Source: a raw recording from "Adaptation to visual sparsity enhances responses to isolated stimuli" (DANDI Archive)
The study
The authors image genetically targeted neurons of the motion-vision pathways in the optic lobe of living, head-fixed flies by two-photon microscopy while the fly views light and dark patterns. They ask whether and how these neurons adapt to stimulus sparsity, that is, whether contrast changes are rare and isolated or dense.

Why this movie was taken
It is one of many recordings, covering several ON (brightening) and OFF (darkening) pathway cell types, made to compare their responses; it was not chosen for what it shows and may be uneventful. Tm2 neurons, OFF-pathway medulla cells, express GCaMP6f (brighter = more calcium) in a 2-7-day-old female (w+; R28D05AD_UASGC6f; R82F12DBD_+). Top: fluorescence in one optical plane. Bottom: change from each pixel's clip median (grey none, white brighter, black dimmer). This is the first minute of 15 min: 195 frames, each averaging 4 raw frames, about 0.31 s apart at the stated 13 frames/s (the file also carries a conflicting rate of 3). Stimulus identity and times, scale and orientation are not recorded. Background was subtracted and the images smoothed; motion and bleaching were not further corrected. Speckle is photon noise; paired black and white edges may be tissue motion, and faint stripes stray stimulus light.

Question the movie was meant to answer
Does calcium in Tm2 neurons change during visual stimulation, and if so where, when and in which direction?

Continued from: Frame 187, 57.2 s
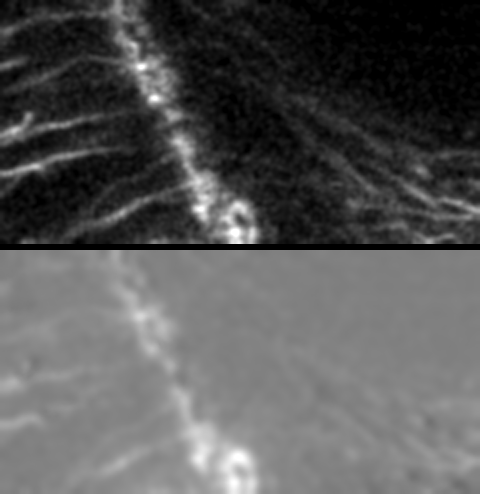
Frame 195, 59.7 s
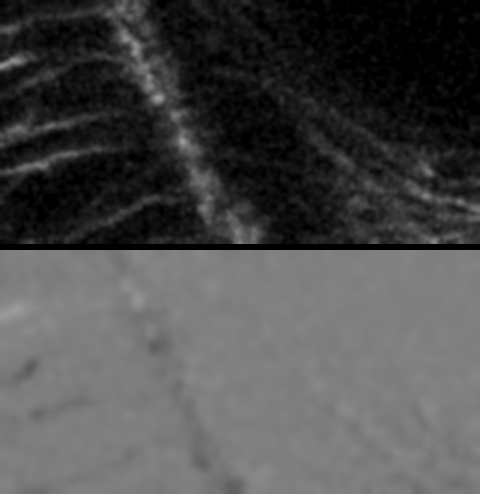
The Tm2 columns finish their upper-first response and return to rest over one to two seconds, with calcium clearing unevenly. At 57.5 s the lower band has lost much of its excess while the middle neurite and its bead remain raised and the hooked process rises a second time; by 58.2 s the middle neurite, its bead and the lower neurite are near or below median. An upper-middle patch of band stays slightly raised to about 58.5 s, the hooked process and the lowest end of the band intermittently to about 59.1 s, probably from a little continued calcium entry there. The upper side, first to start, is therefore among the last to settle completely.

By 59.7 s the middle and lower neurites and most of the band lie below median, consistent with little calcium entry and resembling earlier dips between responses. One upper fibre and a nearby bead brighten weakly, but the hook has faded from view, so a small tissue shift may contribute. Over this minute, Tm2 columns repeatedly gained calcium in staggered bouts, then cleared it; without stimulus times, visual drive remains an inference.

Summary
Tm2 neurons carry OFF signals from medulla to lobula in column-by-column map order. In other work, darkening depolarises them and brightening lowers their calcium (PMC8371135). Here the neurites of neighbouring columns and a beaded layer, probably their arbors in the proximal medulla, repeatedly gained and cleared calcium. The first response stayed high in the middle and lower columns for about 3.5 s and ended abruptly by 4.3 s. Nine later shared responses, near 8.0, 13.0, 20.0, 25.0, 32.5, 37.5, 44.5, 49.4 and 56.8 s, were brief, mostly 0.4-0.9 s wide at half height. Gaps alternated between about 5 and 7.3 s, making a cycle of about 12.3 s (at the stated frame rate).

Columns were recruited in staggered order, and the order alternated without exception: from the upper side near 8, 20, 32, 44.5 and 57 s, from the lower side near 13, 25, 37.5 and 49 s. Between responses, calcium often fell below median, as at 59.7 s, consistent with little calcium entry. Each column thus seems to report its own local drive, probably darkening.

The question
Partly. Tm2 calcium clearly changes: brief increases occur in the neurites and along the band, which roughly doubles in brightness, with smaller dips between them. The frames at 12.9 and 32.3 s show strong increases, 45.5 s shows a fading one, and 0.0 and 59.7 s show low states. Fibres in the distant tangle, probably axons in the second optic chiasm, brighten at the same times but by only about 15%. The rises recur in fibres and band together, in column order, so movement, bleaching or stray light cannot explain the main events, though movement blurs small ones.

The regular timing and reversing order point to visual drive. Without stimulus times, the movie cannot prove it, identify darkening as the trigger, or test adaptation to sparsity.

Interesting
1. *Recruitment order reverses with every response.* A dark feature may cross the columns back and forth; fixed cellular delays would not reverse. I am confident of the reversal, seen in all nine brief responses, less of its cause. Mapping each column's receptive field and aligning responses to stimulus times would test it.

2. *The first response outlasts later ones and stops suddenly.* It held for about 3.5 s. Another fly's Tm2 recording also opens with a plateau that drops at 4.3 s, and in an L5 recording the first strong responses begin at 4.0-4.3 s. The plateau therefore probably belongs to an opening period before the programmed stimulus, such as a dark or static screen, rather than to adaptation. Confidence is moderate; the stimulus log would settle it.

3. *Calcium can linger in one stretch of band.* The upper-middle band loaded early at 44.3 s, peaked at 44.9 s and remained raised at 45.5 s, when the lower neurite was near median. Terminals may regulate calcium locally, or out-of-plane cells may contribute. Confidence is moderate for the pattern, low for its cause. Single-cell labelling, volumetric imaging, and paired voltage and calcium imaging could tell.

